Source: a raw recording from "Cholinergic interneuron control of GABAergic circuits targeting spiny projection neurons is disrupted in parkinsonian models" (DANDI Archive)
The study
The authors ask how striatal cholinergic interneurons control GABAergic circuits that target spiny projection neurons, and compare healthy mice with mouse models of Parkinson's disease. This part images acetylcholine release in 280 µm sagittal brain slices.

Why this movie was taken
It is one of many repeated trials collected to compare electrically evoked acetylcholine signals between control and Parkinson's-model mice; it was not chosen for what it shows. This is a control C57BL/6 male (mouse 1, slice 1, field 4, trial 1). Two-photon imaging (920 nm) of striatum with GRAB-ACh3.0, a membrane sensor that brightens when it binds extracellular acetylcholine. Left: fluorescence, fixed contrast. Right: dF/F against the 3 s before the pulse, from -20% (black) to +150% (white). The field is a disc 50 µm across; black corners and central dot are unscanned. The clip runs 0 to 12.28 s, 240 frames, about 51 ms apart; the raw file continues to 279 frames. One electrical pulse is logged at 4.95 s, from a bipolar electrode outside the field. Frames are smoothed over 3 frames and in space, so timing and fine detail are blurred; flicker is photon noise. Motion and bleaching are uncorrected. Any drug in the bath is not stated here.

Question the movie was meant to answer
Does the sensor signal change around the pulse in this control field, and if so when, where and for how long?

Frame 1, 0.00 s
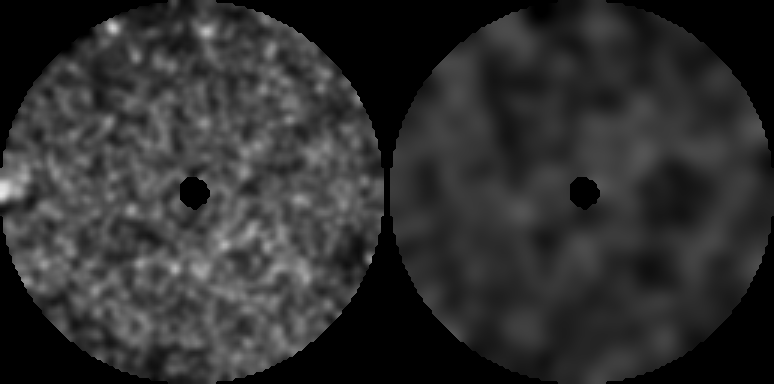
Cholinergic interneurons make up only about 1-2% of striatal neurons, yet each spreads a dense axonal arbor through the neuropil, so this 50 µm disc probably holds many release sites even if it contains no cholinergic cell body. In slices these neurons typically fire on their own at a few spikes per second. Released acetylcholine reaches nicotinic receptors on GABAergic interneurons and dopamine axons, and muscarinic receptors on spiny projection neurons and on the cholinergic terminals themselves, where M2/M4 receptors curb further release; acetylcholinesterase clears it quickly. GRAB-ACh3.0, built on a muscarinic receptor, sits in the membrane and reports extracellular acetylcholine, not spikes. The coming pulse should excite cholinergic axons together, testing how much transmitter they release and how long it lingers.

For now the tissue is unstimulated. Sensor-bearing membrane fills the field as fine-grained neuropil, with dimmer patches that may be somata or vessels excluding it, and one bright spot at the edge that could be a strongly expressing process or autofluorescent debris. The dF/F is low and patchy, near or slightly above its later reference level, with no distinct release site. Ambient acetylcholine may still occupy some sensor, but dF/F cannot measure that standing level.

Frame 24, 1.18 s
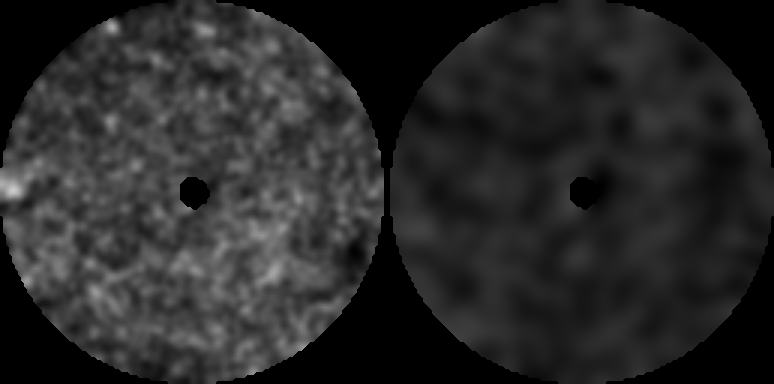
The striatal neuropil stays at rest, with no acetylcholine transient that stands out from the flicker. Bright and dark patches in the dF/F change place from one moment to the next, and none persists or spreads as a release site should. That does not mean the cholinergic interneurons are silent: if their axons fire out of step, small releases cleared by acetylcholinesterase would probably blend into a steady ambient level, and single-terminal events could be lost in the noise and smoothing.

The sensor signal sinks smoothly over this first second, from about 10% above its later reference to about 3%. Early photobleaching is the simplest explanation, since the fall is fieldwide and the bright structure at the edge fades by a similar amount; a small drop in ambient acetylcholine cannot be excluded. That structure keeps its place and outline when moments are averaged, so its changing look is photon noise and does not yet tell a sensor-rich process from debris. The dark pocket near the opposite edge persists, consistent with a soma or vessel excluding sensor membrane.

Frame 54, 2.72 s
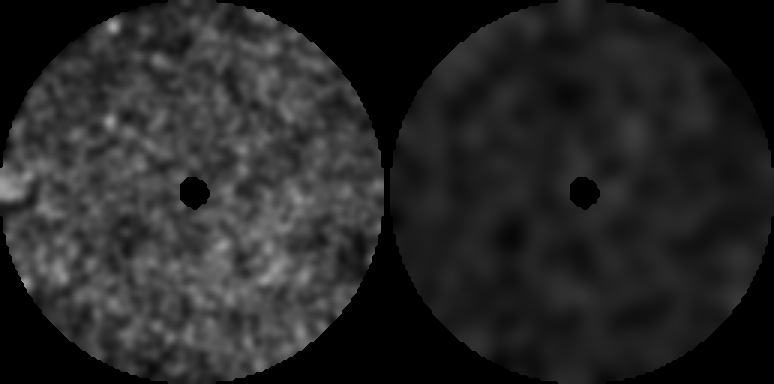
The striatal neuropil is still at rest: acetylcholine shows no fieldwide rise and no site of repeated release. Patches of higher dF/F, such as those at 1.44 and 1.70 s, are gone or displaced a quarter of a second later, and are no stronger than the flicker elsewhere. A synchronous burst or pause among the cholinergic interneurons would probably shift the signal across much of the disc, so the nearly flat trace argues against a large one here. It fits unsynchronised firing balanced by acetylcholinesterase, but would look the same if the axons were nearly silent.

From about 1.95 s the tissue is inside the pre-pulse reference period, so dF/F near zero is partly built in; the stability between moments is the better evidence. The remaining drift, from about 3% to under 1%, continues the earlier fieldwide decline at a slower pace, as bleaching would. The bright edge structure fades by a few percent with it and keeps its curved outline, so it gives no sign of tissue movement.

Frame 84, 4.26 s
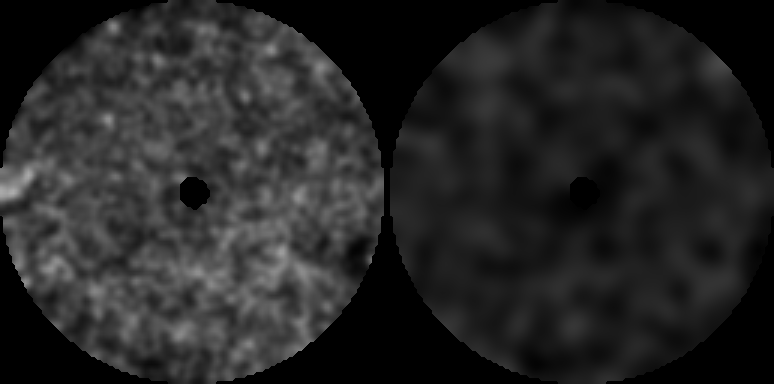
The cholinergic axons still produce no synchronous release that the sensor can resolve, so the striatal neuropil approaches the pulse, about 0.7 s away, from a steady baseline. Local dF/F patches reverse rather than build: the neuropil beside the unscanned centre is slightly raised at 3.75 s but low by 4.26 s, which is flicker rather than a terminal releasing repeatedly.

This quiet period matters because recent firing and M2/M4 autoreceptor tone are thought to limit how much acetylcholine the next spike releases. Without a visible burst just beforehand, the pulse probably meets terminals in their ordinary resting state, though the sensor cannot show how depressed they already are.

The bright edge structure and the dark pocket opposite both stay in place with unchanged outlines once moments are averaged, so the same tissue is in view and the later response can be read against a stable field.

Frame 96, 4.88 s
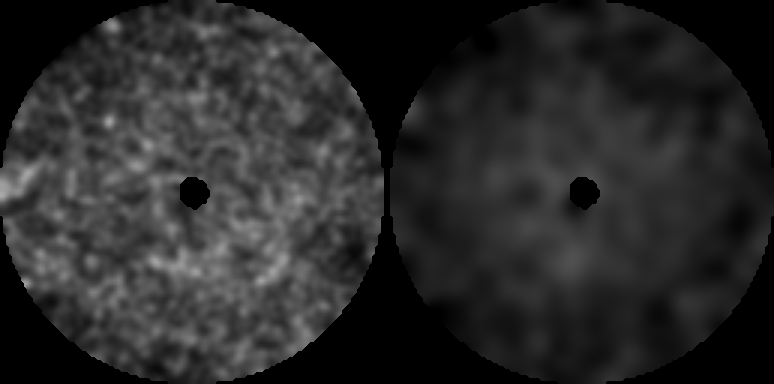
Acetylcholine release is probably just becoming visible here, driven by the pulse rather than by spontaneous firing. The neuropil stays flat through 4.78 s, then at 4.88 s dF/F rises modestly across a broad central region, while much of the rim stays near baseline. This is larger and more coherent than the earlier drifting patches. The label precedes the logged pulse by about 70 ms, but the 3-frame smoothing can carry the first post-pulse signal backward, so this is not good evidence for a release before stimulation.

If the rise is evoked, the pulse has probably excited cholinergic axons, and calcium entry at their varicosities has released acetylcholine onto nearby sensor. The central bias need not mark a hotspot: if the disc is scanned in a spiral from the rim inward, the centre would be sampled later, after the pulse. A spontaneous synchronous event is less likely but not excluded until the next frames show whether the signal grows and fills the field.

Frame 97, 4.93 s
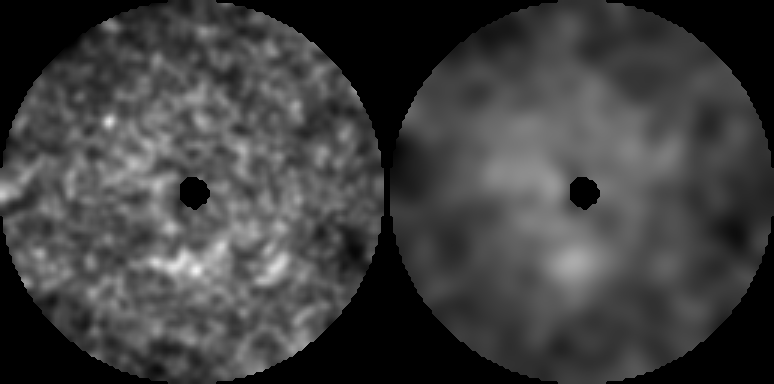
Cholinergic axons are now releasing acetylcholine across most of the field. The rise begun at 4.88 s has grown within one frame to roughly 50-60% dF/F in the inner neuropil, and the rim has begun to follow at about 20%. This growth makes a pulse-evoked volley much likelier than chance spontaneous synchrony; the label is still about 20 ms before the logged pulse, but one scan lasts about 51 ms, so the pulse probably falls within it.

The patch of neuropil about 9 µm from the unscanned centre, already faintly raised at 4.88 s, now reaches 80-90%, and raw fluorescence brightens there too. Unlike the earlier flicker it has stayed in place and grown, and it stands well above neuropil at the same distance from the centre, so it may hold clustered active varicosities. No wave crosses from one side, as expected if axonal spikes cross 50 µm in well under a frame.

The dark pocket responds little, supporting a soma or vessel. The bright edge structure does not brighten at all, which suits non-sensor fluorescence, or sensor that extracellular acetylcholine cannot reach.

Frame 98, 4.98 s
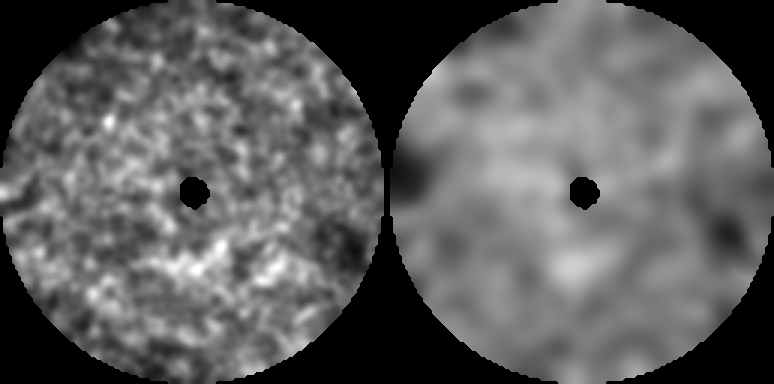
Cholinergic axons have now raised acetylcholine across almost the whole field. In about 50 ms, dF/F climbs from roughly 20% to 60% at the rim and from 25-35% to about 65-70% just inside it, while the inner neuropil goes from about 55% to 80%. The rim catching up so fast supports the idea that the earlier central bias came mostly from scan timing and smoothing, not from acetylcholine spreading outward; other control fields in this study show the same centre-first order. A dense axonal arbor excited nearly at once would give this even filling, with overlapping release from many varicosities leaving little neuropil untouched.

The patch some 9 µm from the unscanned centre gains about as much as the inner neuropil around it, reaching about 105%, so it keeps its lead through more release or a larger sensor response there. The dark pocket and a smaller spot toward the opposite rim lag, as expected of somata or vessels. The edge structure still does not brighten while neighbouring membrane responds, as expected of non-sensor fluorescence.

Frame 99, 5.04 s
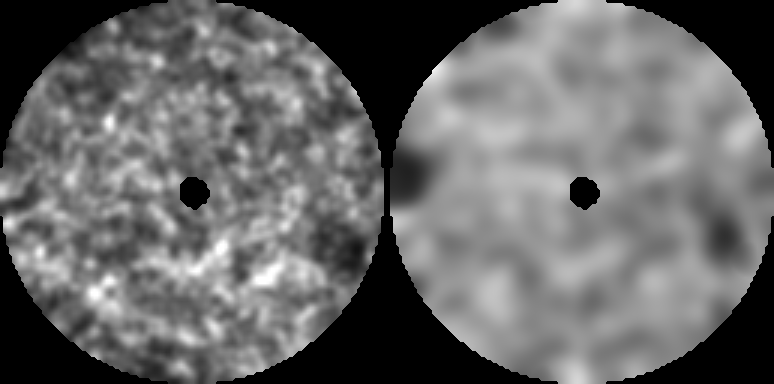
The acetylcholine transient is at or near its peak. Sensor binding in the inner neuropil is already level at about 80% dF/F, while the outer neuropil still climbs from about 60% to 75%, so the two are now almost equal and the field averages about 77%. A single volley should empty vesicles within milliseconds, so the rim's late gain probably reflects scan timing and frame smoothing, with some sensor kinetics, more than continued release. Acetylcholinesterase is presumably already removing free transmitter, which the slower-unbinding sensor would not yet show.

The patch some 9 µm from the unscanned centre slips from about 105% to 90%, while other patches nearer the rim brighten to a similar level. Its lead over the surrounding neuropil has narrowed but not vanished, so it could still mark more active varicosities; at this moment several places compete with it. The dark pocket and the edge structure remain low, so their lag is not simply a delayed rise.

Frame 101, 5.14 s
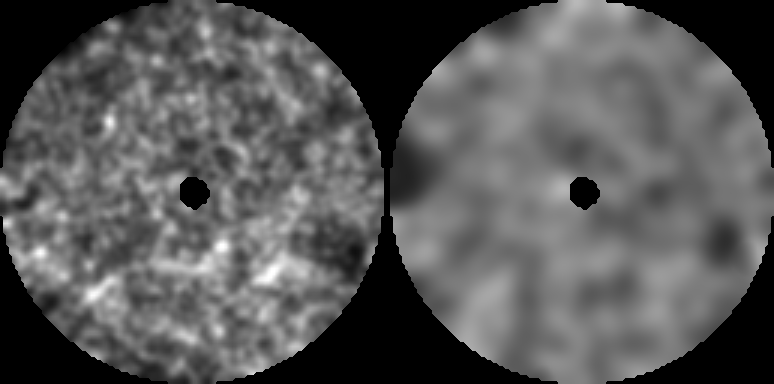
Acetylcholine signalling has passed its peak, and the sensor is now losing bound transmitter across the whole field. Typical neuropil falls from about 77% dF/F to 69% within one frame and about 58% by 5.14 s, with raw fluorescence dimming too. The fall begins within about 0.1-0.15 s of the pulse, which suggests one brief volley rather than sustained firing. Acetylcholinesterase and dilution are probably removing free transmitter. Sensor unbinding should lag behind this, so acetylcholine itself may already be much lower. M2/M4 autoreceptors could be restraining further release, but these frames cannot show that.

The neuropil declines nearly together, without a retreating front, as expected if clearance acts everywhere rather than acetylcholine draining from one source. Two places hold higher. The patch some 9 µm from the unscanned centre, first to stand out at onset, keeps about 73%, so release there may be stronger or longer. A smaller patch touching the unscanned centre stays near 90-105%, although sparse sampling at that border makes it less reliable. The dark pocket and the edge structure still respond little.

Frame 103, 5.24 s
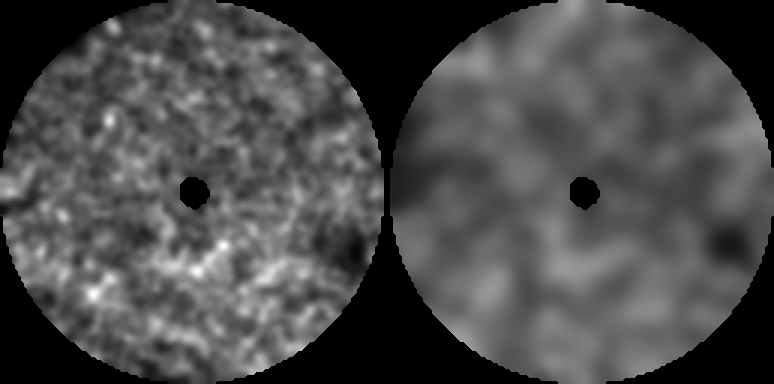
Acetylcholine signalling keeps collapsing across the striatal neuropil, with no second volley. Typical dF/F falls from about 58% to 50% at 5.19 s and 43% by 5.24 s, a little over half the peak about 0.2 s after it. Acetylcholinesterase has probably removed much of the evoked transmitter, with sensor unbinding adding its own lag; in other striatal slices, partly inhibiting the enzyme lengthens this sensor's decay (PMC13449880), so clearance normally helps set it. Nicotinic receptors on GABAergic interneurons would therefore see a brief pulse, whereas muscarinic signalling downstream could outlast it.

The patch touching the unscanned centre rejoins its surroundings by 5.24 s, so noise or sparse sampling explains it better than prolonged local release. The patch some 9 µm out behaves differently: it holds about 72-74% while the field drops, which is far outside the flicker. The outer part of the sensor-rich side also keeps about 54%, against 39-41% in the neuropil across the centre. Transmitter is probably being released longer, or cleared more slowly, on that side. The dark pocket is back near baseline, consistent with little sensor membrane there.

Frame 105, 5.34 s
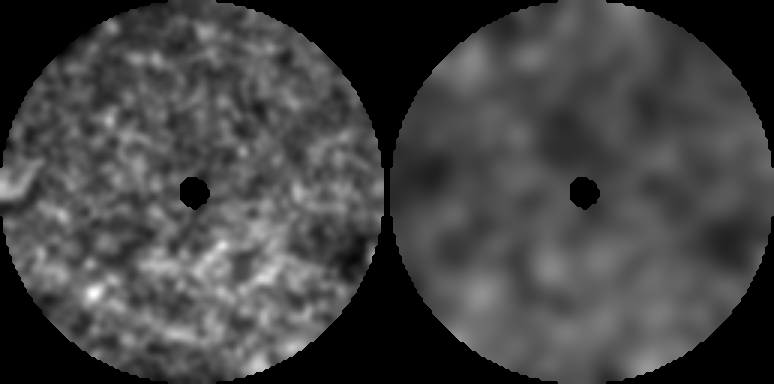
Acetylcholine signalling is still fading across the striatal neuropil, but more slowly: typical dF/F goes from about 43% to 38% and then 34%, losing about 4-5 points per frame against 8-10 just after the peak. Such a tail could come from sensor gradually releasing bound acetylcholine after most free transmitter has been hydrolysed, or from a small continuing supply of acetylcholine, and the fieldwide average alone cannot separate the two. No rebound appears, so the axons show no second synchronous volley.

The decay is uneven, however. The outer part of the sensor-rich side still holds about 47%, while neuropil beyond the unscanned centre is down to about 30%, although both peaked at similar levels. The same sensor should unbind at similar rates in both places, so longer release or slower clearance on the sensor-rich side is now the likelier reading. The patch some 9 µm from the centre finally gives way, from about 72% to 50%.

The bright edge structure keeps its place and outline, which argues against tissue movement behind this difference.

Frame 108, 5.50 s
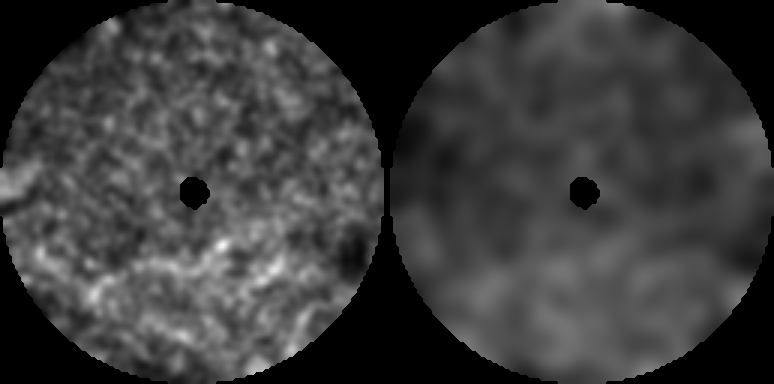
The sensor is still letting go of acetylcholine, but not at the same pace everywhere. Across the half of the neuropil beyond the unscanned centre, dF/F slips from about 30% to 20% over 0.16 s, whereas the outer sensor-rich side only eases from about 47% to 40%. With no fresh rise elsewhere, a second synchronous volley of the cholinergic axons is unlikely.

Both sides reached similar peaks, and one sensor should unbind at similar rates throughout, so the gap points to a difference in acetylcholine itself: axons on the sensor-rich side may still be releasing out of step, or acetylcholinesterase may be weaker there. The pattern holds its place from moment to moment, unlike the reshuffling flicker before the pulse. Raw fluorescence on that side shows strand-like membrane standing out, as expected where the sensor remains bound. A focus shift is a weaker explanation, because the bright edge structure and other landmarks neither move nor change outline.

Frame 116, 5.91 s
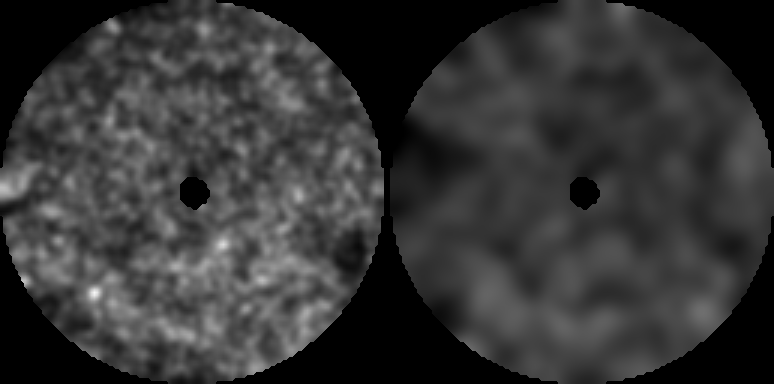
The acetylcholine decay now stalls across the field, which suggests that the cholinergic axons are supplying more transmitter, though without a second sharp volley. Beyond the unscanned centre dF/F stays near 19-21% from about 5.5 to 5.7 s and is still about 16% at 5.91 s; the outer sensor-rich side goes from about 37% to 27%. The fieldwide time constant lengthens from about 0.36 s just after the peak to about 1.2 s. Sensor unbinding alone should not pause, and three other control fields in this study had fallen to about 5% or less by 5.91 s, so scattered, unsynchronised release is the best reading.

One possible source is rebound firing. In other striatal slices a spike in one cholinergic interneuron pauses its neighbours through GABAergic circuits, often followed by faster firing (PMC7547109). This movie records no spikes, and slower local clearance could contribute.

An elongated patch on the sensor-rich side stands out from 5.65 to 5.75 s and still holds about 40% at 5.86 s. It lies on a bright punctum of sensor membrane already present before the pulse, so acetylcholine may linger or be released there for longer. Landmarks have not moved, so a focus shift is unlikely.

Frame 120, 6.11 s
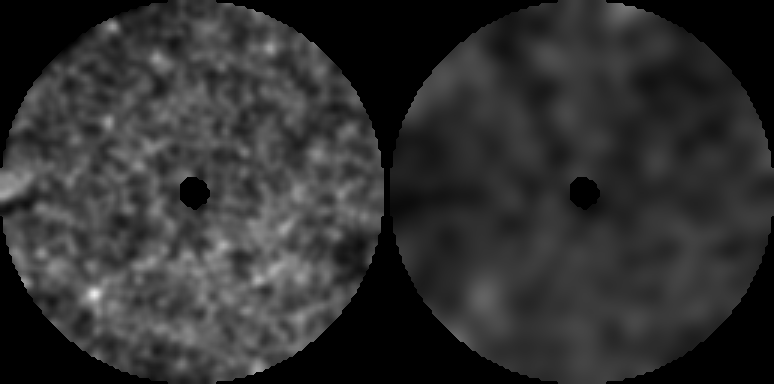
The stalled acetylcholine signal is now giving way across the striatal neuropil, about 1.1 s after the pulse, and the cholinergic axons show no second volley. Typical dF/F falls from about 18% to 11-12% over 0.2 s, a rate close to the fast decay just after the peak. A tail set only by slow sensor unbinding should not speed up again, so the extra supply that probably held the signal up seems to be ending. Both sides share the drop: the sensor-rich outer neuropil goes from about 27% to 18%, and the neuropil beyond the centre from about 17% to 10%.

The sensor-rich side therefore still stays higher, as it has throughout the decay, which keeps longer release or slower clearance there plausible.

One compact patch on that side remains near 35-40% while its surroundings dim around it, and it sits on the bright punctum of sensor membrane seen before the pulse. It is a leftover rather than a new rise. Acetylcholine lingering at, or still released near, one small cluster of varicosities would fit, although this sensor-bearing structure is too small to identify.

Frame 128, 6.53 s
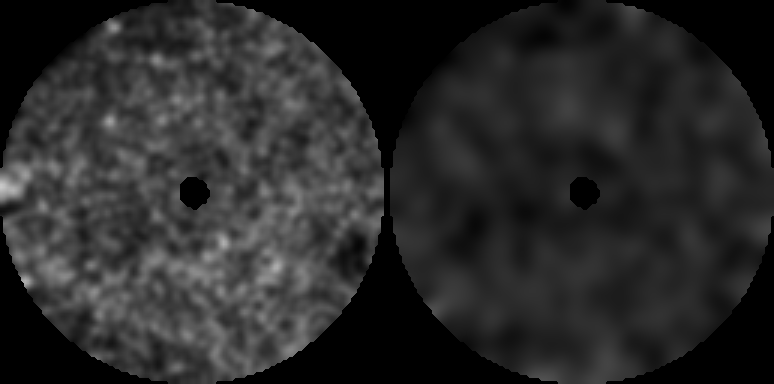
The acetylcholine sensor has almost returned to rest about 1.6 s after the pulse, and the cholinergic axons show no second volley. Typical dF/F falls from about 11-12% to about 4%. The sensor-rich side is still a few points above the rest, about 6-8% against 3-4%, but the gap is closing along with the transient. That is what slower local clearance or longer local release would do; a standing difference in sensor brightness would not fade this way. The small remainder could be unbinding sensor, a little ambient acetylcholine from tonic firing, or baseline drift.

The compact patch on the sensor-rich side weakens to about 30% at 6.17 s and about 15% by 6.27 s, then fades into the flicker. The bright punctum beneath it dims back toward its pre-pulse contrast but does not disappear, so the structure itself is lasting and its extra brightness was the sensor signal. Acetylcholine held up longest at this site, which fits a local cluster of release sites or poor clearance.

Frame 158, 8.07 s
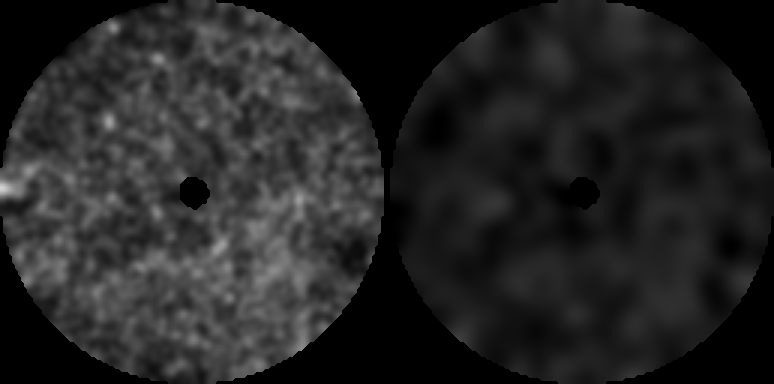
The sensor has returned to its pre-pulse level, so the evoked acetylcholine transient is over within the noise. Typical dF/F drifts from about 4% to around zero, mostly by 7.0-7.3 s, or 2.0-2.4 s after the pulse, then stays nearly flat to 8.07 s. Most of that span was a low tail, since half the signal was gone within about 0.35 s of the pulse.

The cholinergic axons show no rebound volley. In other striatal work these interneurons often pause after a synchronous burst, which could lower ambient acetylcholine, but no fieldwide dip below baseline stands out here. A small dip could hide beneath the sensor's slow unbinding, and uncorrected bleaching could imitate one or lower the apparent endpoint.

Faint dF/F patches reshuffle between moments as they did before the pulse, so none marks a releasing varicosity. The two sides of the neuropil come within about 2% of each other, so the slower decay on the sensor-rich side has run its course and left no lasting offset.

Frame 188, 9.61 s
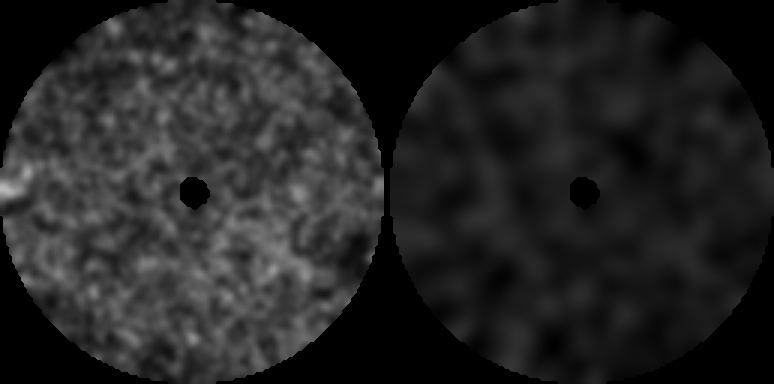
The striatal neuropil stays at rest from about 3.1 to 4.7 s after the pulse. The cholinergic axons show no delayed or spontaneous synchronous release, and dF/F remains within a few percent of zero while its faint patches reshuffle. The evoked release therefore left no visible lasting rise in acetylcholine. The interneurons have probably resumed unsynchronised firing balanced by acetylcholinesterase, but near-silence would look the same. A flat sensor also does not show that terminals have recovered: release may stay depressed after a pulse, and only a second pulse would test that here.

Typical dF/F slides from about -1% at 8.3-8.7 s to about -3% by 9.6 s. Bleaching explains this more simply than a late pause in cholinergic firing, because the decline is gradual and fieldwide and continues the drift seen before the pulse. The edge structure holds its place and outline.

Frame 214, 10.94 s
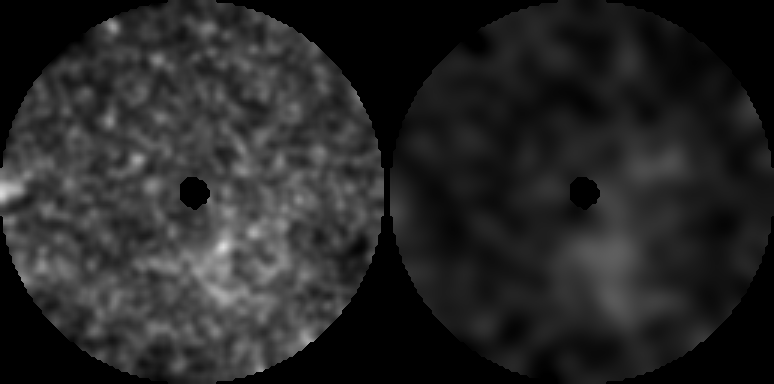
A local patch of striatal neuropil has probably just received spontaneous acetylcholine, about 6 s after the pulse and with no second pulse logged. The field stays flat through 10.84 s. By 10.94 s a zone roughly 10 µm across on the sensor-rich side, centred about 10 µm from the unscanned centre, reaches about 30-40% dF/F, with a weaker patch beyond the centre at perhaps 20-25%. Raw fluorescence brightens in the main zone too, and the rise is more than twice the strongest flicker at rest.

Much of the remaining neuropil stays near baseline, so this is not another volley like the evoked one. The zone adjoins the patch that stood out at the onset of the evoked response, their centres being about 5 µm apart, so this neuropil may be richly supplied with active varicosities. One cholinergic axon firing on its own, with several neighbouring varicosities releasing together, would suit such a confined signal; acetylcholinesterase would limit its spread. A focus shift is unlikely, because the edge structure and other landmarks stay in place with unchanged outlines. A brief decay would further favour release.

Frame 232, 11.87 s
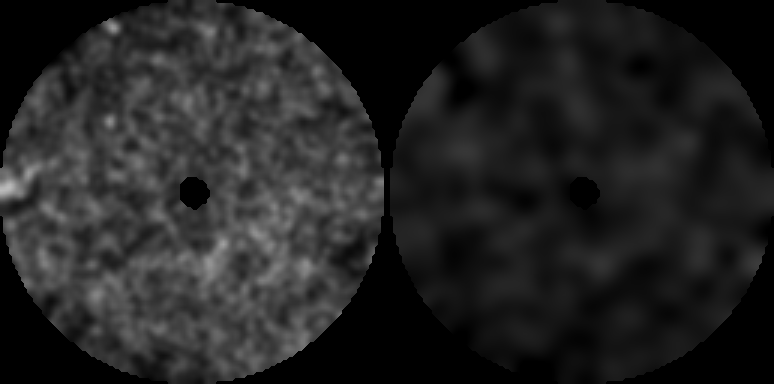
The local acetylcholine signal peaks and fades within about half a second, and the striatal neuropil returns to rest. The main zone crests near 40-50% dF/F at 11.00 s, then falls to about 25-35% at 11.10 s and 16-22% at 11.25 s, and is nearly lost in the flicker by 11.41 s. The weaker patch beyond the unscanned centre fades by 11.10 s, just as neuropil about 6 µm further out briefly rises to 25-30%; that is gone by 11.20 s.

This decay, with a time constant near 0.3 s, resembles the fast phase just after the pulse and lacks its long tail, which supports spontaneous release from one axon, or a few, cleared by acetylcholinesterase and followed by sensor unbinding. The later rise further out could reflect varicosities of the same or a nearby axon releasing slightly afterwards, but it is small enough that noise could shape it. A focus shift does not explain the event: landmarks stay in place, and the zone returns to its earlier brightness. No fieldwide volley follows through 11.87 s.

